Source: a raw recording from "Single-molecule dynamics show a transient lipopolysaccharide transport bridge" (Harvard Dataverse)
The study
The authors image single dye-labelled subunits (LptA, B, C, D or E) of the machine that carries lipopolysaccharide (LPS) from the inner to the outer membrane of bacteria (inferred to be live Escherichia coli), and follow their movement and spot lifetimes. Other datasets include induced LptC variants and LpxC inhibition.

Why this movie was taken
It is one of several untreated LptE recordings in a set covering each subunit at 0.1 s per frame for tracking. Yellow to white is labelled LptE, an outer-membrane lipoprotein. The file name mentions 20 µM IPTG and a JF dye; the tag and exact dye are not stated. Blue is cell bodies from one inverted phase-contrast still taken about 20 s earlier, repeated in every frame and possibly offset, so it cannot show change. TIRF lights only the cell side next to the coverslip. Single panel, 30.7 µm square, 0.080 µm per pixel; 150 frames, 0.10 s apart, 0 to 15.2 s of a 51 s recording. No stimulus. The crop was chosen as spot-rich, lightly smoothed, background-subtracted, with fixed contrast; bright objects saturate, and bleaching and drift are uncorrected. Spots may vanish by bleaching, blinking or leaving the lit zone; some may be dye on glass.

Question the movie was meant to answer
Where are LptE spots relative to the cells, how much does each move, if at all, and how long does it stay visible?

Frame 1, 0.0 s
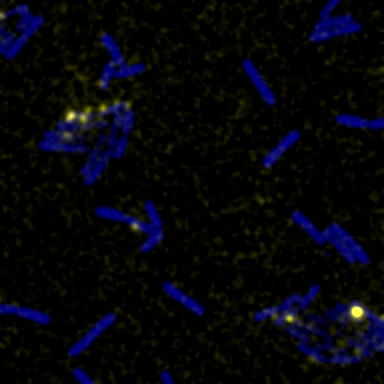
These rod-shaped bacteria, inferred to be *E. coli*, build their outer membrane's surface layer from LPS. In work elsewhere, LptB2FG uses ATP to extract LPS from the inner membrane and push it along a periplasmic bridge of LptC, LptA and the LptD N-terminal domain. LptE, a lipoprotein anchored in the outer membrane, plugs the LptD β-barrel, helping it assemble and insert LPS into the outer leaflet. Most LptE should therefore sit in LptDE complexes, and since outer-membrane proteins generally diffuse little, I would expect confined spots. The recording tests this by asking where labelled LptE sits, how far it moves and how long it stays visible.

At the start, detectable LptE is sparse and uneven: most isolated cells carry no clear spot, which probably reflects sparse labelling and the thin lit zone rather than cells lacking LptE. Several spots line one edge of a cell cluster, one lies on a cell in a small branched group, and another lies among crowded cells. The edge spots could be envelope-bound LptE or dye on glass, because the earlier cell image may be offset. The saturated spot in the other large cluster probably holds many dyes, as an aggregate or debris, so it is a poor guide to single LptE. One frame cannot yet show mobility.

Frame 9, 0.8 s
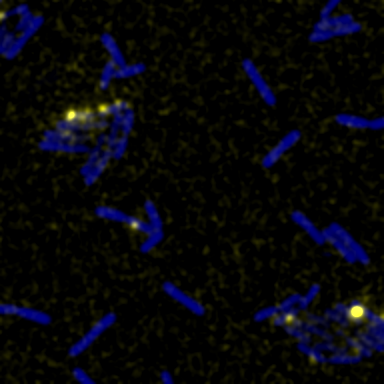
LptE is behaving as if held in place. The spots along the cluster edge, the one in the branched group and the one among the crowded cells all keep their positions for 0.8 s, within roughly 0.1 µm. A protein diffusing freely in a membrane at about 0.1 µm²/s, typical of many inner-membrane proteins, would usually stray about half a micrometre in this time. The confinement fits LptE plugged into LptD, with the β-barrel probably hemmed in by crowded outer-membrane proteins and LPS. It does not prove this, because dye stuck to the glass would be just as still.

Brightness changes more than position: the edge spots and a fainter one inside the cluster rise and dim between neighbouring frames. This is probably blinking, photon noise or small shifts in depth within the lit zone, so it says nothing about LptE leaving its complex. Most persistent spots have outlasted this interval, too short to estimate their lifetimes.

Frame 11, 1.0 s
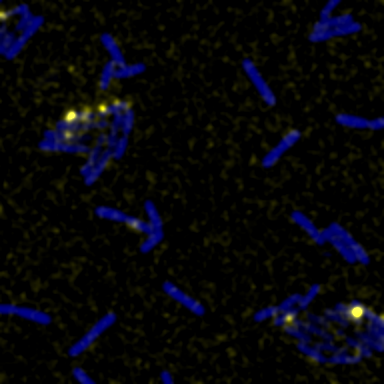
LptE stays confined over these 0.2 s, and no spot visibly travels along a cell. The spot among the crowded cells weakens by about a quarter at 0.9 s and is back by 1.0 s in essentially the same place. Even at its weakest it stands far above background, and a steady label imaged for 0.1 s at a time swings this much through photon noise alone. The simplest reading is therefore one labelled LptE, or a small group, that stays put throughout, with no need for blinking, departure or replacement.

The spot in the branched group dims by 1.0 s without moving away, while the fainter one inside the edge-lined cluster is clearer at 0.9 and 1.0 s. Both changes are within the same kind of flicker, so neither shows LptE leaving or joining LptD. The short interval adds little on mobility, and glass-bound dye remains possible.

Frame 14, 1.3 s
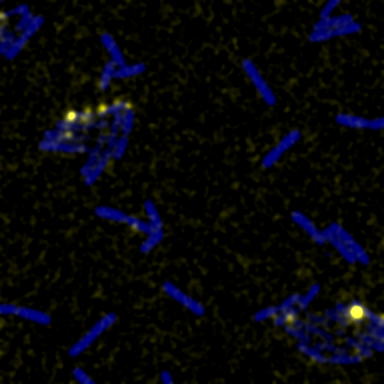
LptE shows no travel at its persistent sites over these 0.3 s: the spots along the cluster edge, in the branched group and among the crowded cells stay where they were, as expected if LptE is held in LptDE complexes. The crowded-cell and branched-group spots vary in brightness but remain well above background.

One isolated cell behaves differently. A signal near its pole is faint and spread at 1.0 s, compact and clearly above background at 1.1 s about 0.4 µm farther from the tip, and gone by 1.2 s. It is too bright to be noise. It could be an LptE molecule that blinked or bleached, or label that moves fast and only pauses in the lit zone, such as LptE not yet held in the outer membrane or free dye inside the cell. One such visit cannot tell these apart, but it is a first hint that not all label in these cells is fixed.

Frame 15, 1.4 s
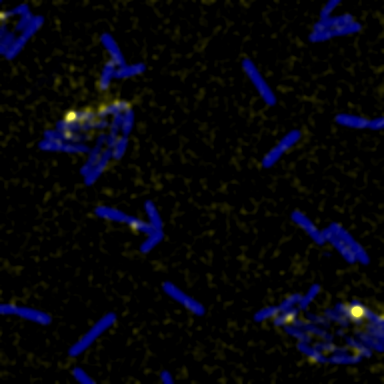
LptE still shows no travel: over 0.1 s the crowded-cell and branched-group spots brighten slightly at their old sites, while along the cluster edge the brightest spot persists and the next-brightest dims by about a third without disappearing.

A general loss of focus or illumination is unlikely, because the crowded-cell spot brightens in the same frame. Photon noise on steady labels is enough to explain these opposite changes, though a brief blink or loss of one dye among several at the next-brightest site is possible. It should not be counted as LptE leaving or as the end of a spot's lifetime.

Faint signals mark two places along the outer margin of the large cluster. They have been there since the first frame, so they are weak, stationary labels and not new LptE arriving. Their position at the cell border fits envelope-bound LptE, but also dye on glass beside the cells.

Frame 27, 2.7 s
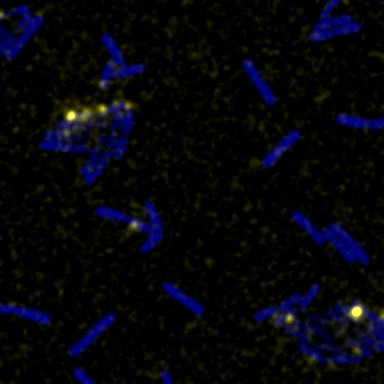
LptE remains held in place, and the next-brightest edge spot's dimming at 1.4 s was momentary. It is back at the same site in the next frame and still bright at 2.7 s, so permanent bleaching or loss of its label is ruled out, and departure with replacement at that exact position is far less likely than noise or a blink.

The edge, branched-group and crowded-cell spots have now kept their sites for 2.7 s, within about 0.1 µm, whereas free diffusion at 0.1 µm²/s would typically carry a protein about 1 µm. This strengthens the case for confinement, as expected for LptE in LptDE, but does not exclude dye on glass.

The branched-group spot brightens to its highest level so far around 2.2 s before easing back. The two faint labels on the large cluster's margin stay in place throughout, varying around a steady level, so they behave like the brighter sites with fewer photons and not like molecules coming and going.

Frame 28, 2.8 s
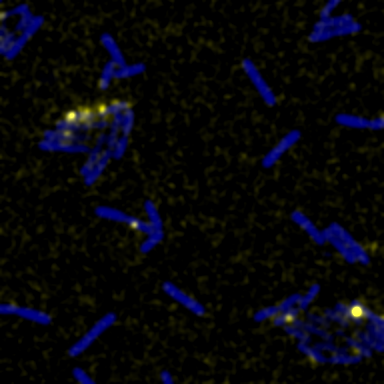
LptE stays held at its sites over this 0.1 s. The branched-group spot becomes more compact and somewhat brighter with its centre unchanged, so its broader look at 2.7 s was probably photon noise rather than LptE moving during the exposure.

Along the cluster edge, the brightest spot and the one at the far end, beside the curved cell, weaken a little, but both stay well above background. Changes of this size are expected from noise on a steady label, so neither marks the end of a lifetime or LptE leaving LptD.

The new event is off the cells: a dim, spread signal appears about 1 µm from a small cell group, where there was none at 2.7 s. It is probably free dye or debris drifting close to the glass, because label held at one place would make a compact spot. It warns that not every signal in the lit zone belongs to an envelope.

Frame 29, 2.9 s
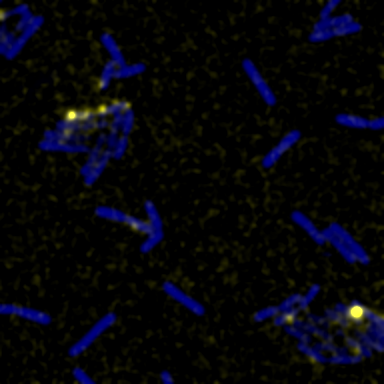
LptE stays at its sites over this 0.1 s. The far-end edge spot beside the curved cell and the brightest edge spot are both in place and little changed, while the signal just beyond the brightest one and the branched-group spot weaken. None of these swings takes a site to background, so they are best read as photon noise or dye flicker on LptE that remains where it was.

The branched-group spot looks dimmer and drawn out along its cell. A similar broad look at 2.7 s was followed by a compact spot at the same centre, so this is not good evidence of LptE sliding along the envelope.

The dim off-cell signal of 2.8 s is gone, so that label stayed in the lit zone for a single frame, quite unlike the sites on the cells. A weak signal at one cell's tip in the three-cell group persists, as it has since the start. It is a stationary label, but one site cannot establish polar LptE.

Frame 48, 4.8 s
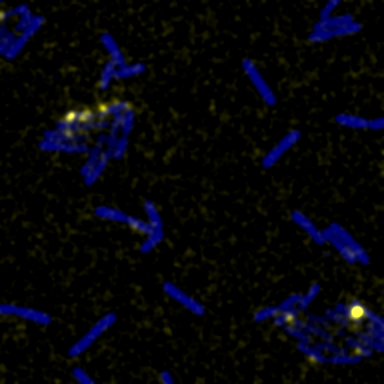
LptE remains confined over these 1.9 s, and the edge, branched-group and crowded-cell spots have now held their sites, to within about 0.1 µm, for 4.8 s. A protein diffusing at 0.1 µm²/s would typically spread over a micrometre in that time, far enough to show along a cell. This fits LptE plugged into LptD in a crowded outer membrane, though dye on glass would look the same.

Brightness now changes in ways that outlast single frames. The crowded-cell site runs about a third dimmer from 3.0 to 4.6 s before rising again, and the branched-group spot is much weaker for most of 3.5 to 4.7 s, dipping lowest at 3.9 and 4.1 s. Lasting lower levels that recover in place suggest a dye in a dark state or a site sitting deeper in the lit zone, not LptE leaving. The brightest edge spot dims at 3.3 to 3.5 s and again at 4.3 to 4.6 s, recovering each time, by 4.8 s nearly to its old level.

The tip label in the three-cell group and those on the large cluster's margin stay put and visible.

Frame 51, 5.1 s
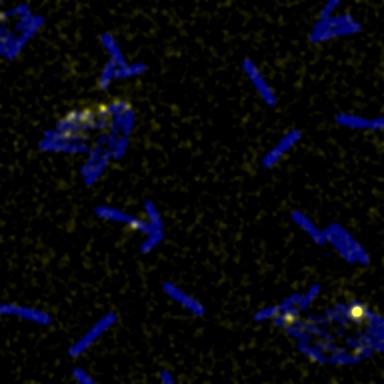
The brightest edge site loses about half its signal in a single step: it holds through 4.9 and 5.0 s, then falls within one 0.1 s frame. What remains at the same place is still as bright as its neighbours, so this site probably holds several labels and one or a few of them went dark or bleached. A drop this abrupt is typical of dyes rather than of a gradual change in the envelope. LptE sliding away is less likely, since no comparable spot appears beside it, though rapid escape of one molecule from the lit zone cannot be excluded. Only later frames can show whether the loss is permanent.

Illumination or focus is not the cause, because the next-brightest edge spot persists and the branched-group spot becomes brighter and more compact at its old centre. The crowded-cell spot also keeps its site. LptE therefore still looks confined, and the edge spot's dimming reports on its dyes more readily than on release from LptD.

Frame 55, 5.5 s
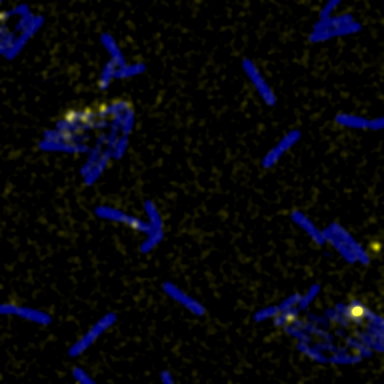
The new signal at 5.5 s is probably not LptE in a cell envelope. It is faint at 5.4 s and a compact spot by 5.5 s, but lies on bare glass about 1 µm from the nearest small cell group, where a dim signal had already passed for one frame at 2.8 s. That is wider than a cell, so it is more likely free dye, debris or a shed membrane vesicle settling on the coverslip, although an offset or cell movement since the earlier cell image cannot be excluded. It shows that off-cell label can enter the lit zone within a frame or two, so off-cell spots should not enter LptE lifetimes.

Along the cluster edge, the dimmed site stays low at 5.2 s and recovers from 5.3 s to roughly three quarters of its earlier brightness. The drop at 5.1 s was therefore only partly reversible, as expected if one of several dyes blinked and another was lost. The branched-group and crowded-cell spots keep their sites, so LptE still looks confined.

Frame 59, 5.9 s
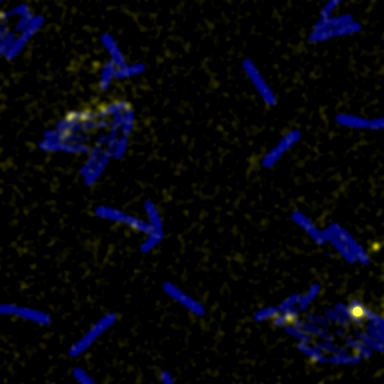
LptE remains confined over these 0.4 s. The off-cell spot now gives a useful comparison: it stays at its landing site, brightest at 5.7 s and dimmer by 5.9 s, and is as still as the spots on cells. It is therefore probably stuck to the glass rather than drifting through the lit zone, and it shows directly that stillness alone cannot identify LptE held in LptDE.

The spot inside the edge-lined cluster is clearest at 5.6 to 5.7 s, then weaker without moving along a cell. The branched-group spot is clear at 5.8 s and falls to about half by 5.9 s at its old site. The crowded-cell spot and the steady tip label in the three-cell group vary within their usual flicker.

At 5.9 s another signal appears on bare glass, about 0.7 µm from the three-cell group. Like the first, it is more likely free dye or debris than LptE in an envelope.

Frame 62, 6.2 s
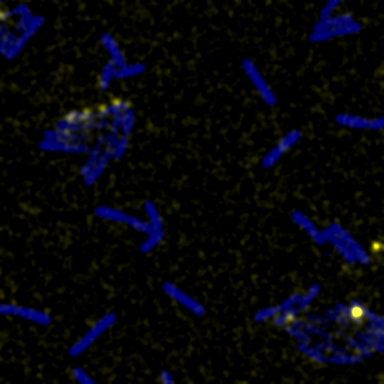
The branched-group spot goes out in one step: at about half brightness at 5.9 s, it is near background at 6.0 s and stays there to 6.2 s. A fall this abrupt, with no spot appearing farther along the cell, is what bleaching or a dark state of one or a few dyes would give, so it says little about LptE leaving LptD. The interval is too short to call it permanent.

Along the cluster edge, the mid-edge spot is brighter at 6.0 s and another, about 1.3 µm farther toward the curved cell, stands out at 6.2 s. This is not LptE sliding along the envelope: both sites have been labelled since the start, and each is still present when the other is brighter. The brightest edge site continues to fade.

The off-cell signal near the three-cell group lasts only 5.9 to 6.0 s, a brief touch of free label on the glass. The label at that group's tip stays in place, and so do the crowded-cell spot and the longer-lived off-cell spot.

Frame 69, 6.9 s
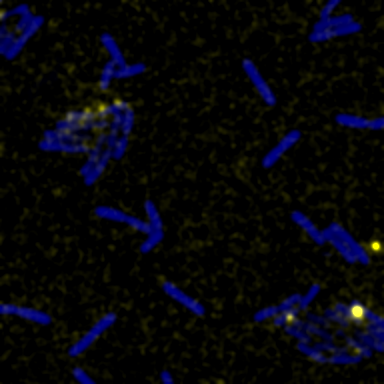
The cluster's brightest edge site has lost more than half of its original signal: it falls through 6.2 to 6.6 s and is lowest at 6.7 s. As it dims, its centre shifts by about 0.1 µm while its neighbours stay put. This is best explained by two or more fixed labels too close to resolve, one of which has gone dark or bleached, rather than by LptE moving. The spot inside the same cluster has also dropped to about half. No spot travels along a cell.

The off-cell spot dims at 6.5 s and recovers by 6.6 s without moving, and the mid-edge spot fades by 6.8 s and returns at 6.9 s. Since label probably stuck to glass also flickers in place, such flicker cannot identify LptE bound in LptDE. The branched-group spot has shown no clear recovery for about 1 s, so bleaching is more plausible, although a long dark state remains possible.

The isolated cell that flashed near its pole at 1.1 s now shows a compact mid-cell signal at 6.8 s, gone by 6.9 s. It stands above background, but a single-frame visit does not place LptE at a division site.

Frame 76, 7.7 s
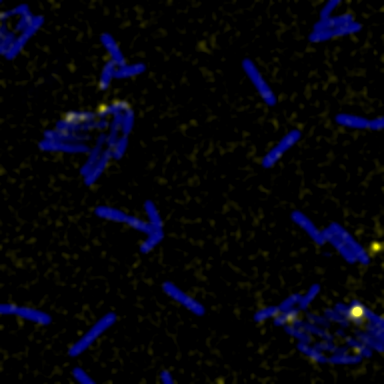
LptE remains confined over these 0.8 s, but one edge label goes out. The weaker spot beside the next site along from the formerly brightest one had been steady from the start. It halves at 7.4 s and is at background by 7.7 s, while the mid-edge spot stays compact and the two nearest sites persist. So abrupt a loss, with no new spot nearby, fits bleaching or a dark state of one or a few dyes. It is not evidence that LptE has left LptD, and focus loss is unlikely.

The spot inside the cluster has weakened further and is close to background at 7.7 s. The edge spot nearer the curved cell varies in place, and the tip label in the three-cell group persists at its pole. The crowded-cell spot is weaker at 7.1 and 7.7 s but stays put.

The branched group shows a weak signal at 7.4 s, too little to count as full recovery, so bleaching of most of its label remains plausible. The off-cell spot has stayed put for about 2 s since landing, so it is probably glass-bound, and it looks as still as the spots on cells.

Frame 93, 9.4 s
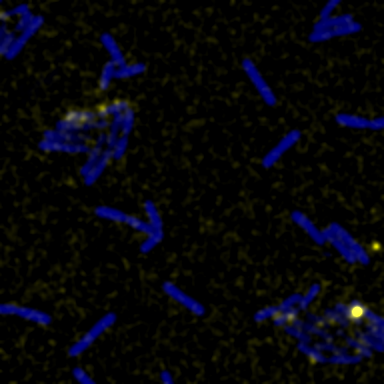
LptE remains confined over these 1.7 s, while a second, short-lived signal appears off the cells. It is absent at 8.6 s, compact at 8.8 s, dimmer to 9.1 s in nearly the same place and gone by 9.2 s. It lies roughly half a micrometre outside the nearest cell's edge, beside the small group near the off-cell spot, so it is probably free dye or debris that touched the glass for about half a second. LptE in that cell's envelope is possible if the earlier cell image is offset. The older off-cell spot has stayed about 4 s, so nonspecific label may produce both short and long lifetimes.

On the cells, the spot inside the edge-lined cluster fades to background by about 9 s, and the edge label lost at 7.7 s has not returned. These losses, with no spot appearing elsewhere, look like bleaching accumulating on fixed label. The branched-group site keeps only a weak signal, clearest around 8.0 s, so some label may remain there. The formerly brightest edge site is weak from 8.9 to 9.3 s, and the mid-edge spot is now the brightest on that edge.

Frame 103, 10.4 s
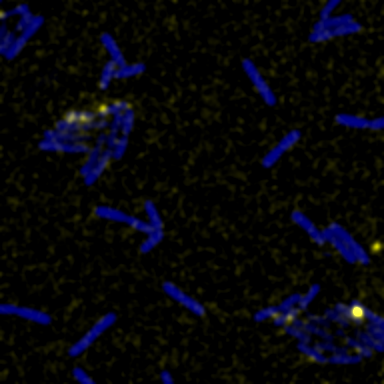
LptE remains confined, and the weakening of the formerly brightest edge site around 9 s was partly momentary: it and its neighbour are compact again by 9.6 s and at 10.4 s, with the mid-edge spot also in place. That site still holds only about half of its early signal, so part of its label has not come back. Edge and crowded-cell sites have now held to roughly 0.1 µm for over 10 s, implying apparent diffusion of order 0.001 µm²/s or less. That fits LptE in LptDE embedded in a crowded outer membrane, but the off-cell spot, still in place after about 5 s, shows that dye on glass can look equally still.

The crowded-cell spot brightens from 9.7 s, peaks at 9.9 s and fades by 10.4 s without moving, while the off-cell spot is weak at 9.6 to 9.7 s and weakest at 10.3 s. These changes are out of step, so focus alone is an unlikely cause. The branched-group site keeps a weak trace of signal, so most but perhaps not all of its label is bleached or dark. Persistent sites give only minimum lifetimes, and some may hold several labels.

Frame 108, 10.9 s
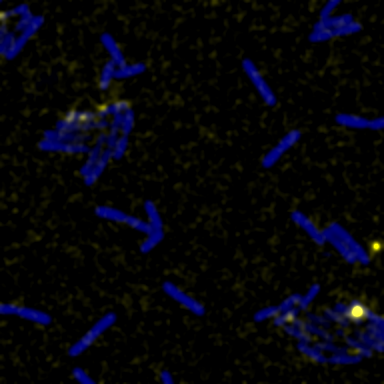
LptE stays confined over these 0.5 s, with no spot travelling along a cell. The clearest change is off the cells: the probable glass-bound spot strengthens between 10.4 and 10.5 s and stays compact and bright to 10.9 s without moving. Its dye may have recovered from a dimmer state or moved slightly closer to the glass; a second label landing there is possible but not needed. Either way, a rise in brightness at a fixed site cannot by itself be read as more LptE joining a complex.

The mid-edge spot weakens by 10.9 s as the off-cell spot stays bright, so a field-wide loss of focus is unlikely. The crowded-cell spot is clearest around 10.6 to 10.7 s, then dims in place. The branched group keeps a weak signal, clearest at 10.6 s, at about a third of its early level. Most of its label has gone, but a remnant seems to stay at the same site, so this was probably a loss of some dyes from a site that held more than one.

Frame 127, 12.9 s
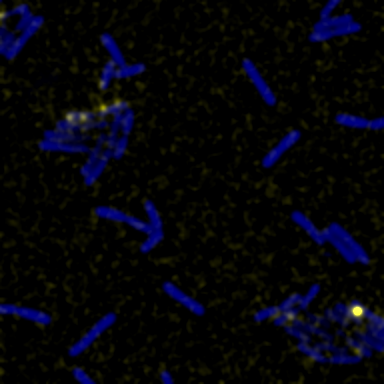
LptE stays confined over these 2.0 s, while the probable glass-bound label disappears. That off-cell spot is still bright and compact at 12.6 s, leaves only a faint residue at 12.8 s and is lost by 12.9 s, with no comparable spot nearby. It had been visible for about 7 s. The edge sites persist as it vanishes, so loss of focus or illumination is unlikely. If it was one dye, bleaching or a dark state would explain the abrupt end. If it was a particle with several dyes, which its brightness allows, detachment from the glass is more likely. Nonspecific label can therefore give a long, still track with a sudden end, much as a confined LptE molecule might.

On the cells, the mid-edge spot is clearest around 11.8 s and weaker by 12.9 s, and the crowded-cell spot is distinct at 12.5 s but faint by 12.9 s. Both keep their sites and have recovered from such dips before, so neither shows LptE leaving LptD.

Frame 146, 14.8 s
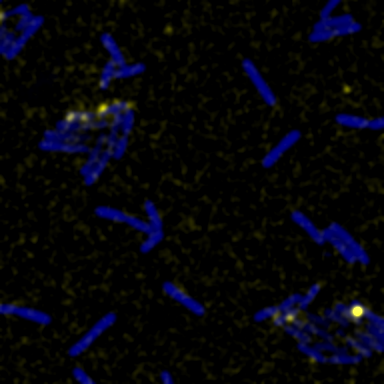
One isolated cell, the one with brief signals at 1.1 and 6.8 s, now gives the best sign of mobile label. A signal lies near one pole at 13.7 s, is weak at both pole and mid-cell at 13.8 s, and lies at mid-cell at 13.9 to 14.0 s, almost 1.5 µm away. One molecule covering that in 0.2 s would need a few µm²/s, far too fast for LptE fixed in the outer membrane. Label loose in the periplasm or cytoplasm, or free dye, could do it; two labels lighting up in turn is the alternative.

Elsewhere LptE remains confined. The mid-edge spot strengthens to 13.9 s and is bright at 14.8 s, and the crowded-cell spot returns by 13.2 s, dips at 13.9 s and recovers, in place. Persistent sites have now held for nearly 15 s, as anchoring in LptDE predicts, without excluding dye on glass. The two labels on the large cluster's lower margin brighten in turn at 13.5 and 13.9 s, but both stay visible at their old sites, so nothing crossed between them. The branched-group trace has gone.

Two spots at 14.8 s lie 2 µm or more from cells, so they are probably free label on the glass.

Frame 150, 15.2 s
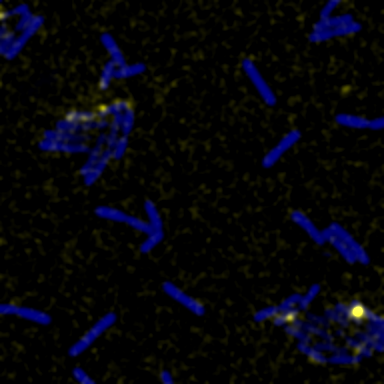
LptE remains confined at its persistent sites to the end of this clip. At 14.9 s most of these sites, on both clusters, dim together by about a quarter and recover over the next frames in place. So widespread a dip is more likely a brief change of focus or illumination than separate dyes blinking, and it does not report LptE leaving LptD. The uneven recovery is within the noise of single spots.

Of the two off-cell signals, one brightens at 14.9 s and is gone by 15.0 s. The other stays at nearly the same site to 15.2 s, weaker at 15.1 s, so it is probably label stuck to glass.

Over 15.2 s, no persistent LptE spot travels along a cell, as expected for LptDE fixed in the outer membrane, though glass-bound dye could look the same. The shifting signal in one isolated cell is the possible exception. Sites still visible at the end give only minimum persistence times, not the residence time of LptE on LptD.

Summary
LPS is extracted from the inner membrane by LptB2FG and crosses a periplasmic bridge to LptDE, where LptE partly plugs the outer-membrane LptD barrel (known from other work, PMC10567701). In this movie, labelled LptE is sparse and, at every persistent site, stationary. Sites along one cluster's edge, among crowded cells, at one cell tip and on the large cluster's margin hold to about 0.1 µm from 0 to 15.2 s. What changes is the amount of visible label. The brightest edge site halves at 5.1 s, partly recovers, and from 6.5 s stays below half its early level. The branched-group spot drops in one step at 6.0 s to a weak trace, which is gone by about 13 s. A neighbouring edge label goes out at 7.4 to 7.7 s, and the one inside that cluster fades between 6 and 9 s. None returns to its early level, and no new spot appears beside them, so bleaching of fixed label is the likeliest cause. An off-cell label arrives at 5.4 to 5.5 s, stays still and disappears at 12.6 to 12.9 s. LptE anchored in LptDE, within a crowded outer membrane, is the likeliest cause of confinement, but this label shows that glass-bound dye can look the same.

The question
The movie answers this partly. Persistent spots lie along one cluster's edge, among crowded cells and, until 5.9 s, in the branched group; most isolated cells carry none. Movement is answered best: no persistent spot travels along a cell, and sites recur within about 0.1 µm throughout. In an LptC recording of the same dataset, about 70% of tracks moved more than 0.2 µm in 0.4 s, against about 4% here, so motion of an inner-membrane subunit would have shown. A replicate LptE recording and one of LptD are nearly as still as this one. One isolated cell is a possible exception, with brief signals that change place. Visibility ranges from one or two frames to at least 15 s, cut short by bleaching and by the end of the clip, so these are neither complete lifetimes nor LptE residence times. Assignment to the envelope is insecure, because the cell image may be offset and off-cell label appears repeatedly.

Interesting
1. One isolated cell shows brief signals near its pole at 1.1 and 13.7 s and at mid-cell at 6.8 and 13.9 to 14.0 s. The last pair, almost 1.5 µm apart in 0.2 s, could be one fast molecule: LptE not yet inserted, or free dye in the cell. Two blinking labels are the alternative, and confidence is low. Faster exposures, and dye-treated cells lacking the tag, would test it.

2. Several edge sites keep their spacing, and the brightest was broader than a single spot and shifted by about 0.1 µm as it lost label, so it probably held two or more. Other work finds LptD in islands and outer-membrane proteins and LPS immobile in *E. coli* (PMC11912417). Stillness is well supported here, islands are not. Two-colour imaging of LptE with LptD or a porin, plus a current cell outline, would test this.

3. A weak label sits at one pole in the three-cell group through the whole movie. It could be LptE retained at an old pole, as old OmpF is (PMC11912417), although that study saw LptD islands distributed randomly. Confidence is low from one site. Mapping many spots by pole age, after pulse labelling and growth, would test it.

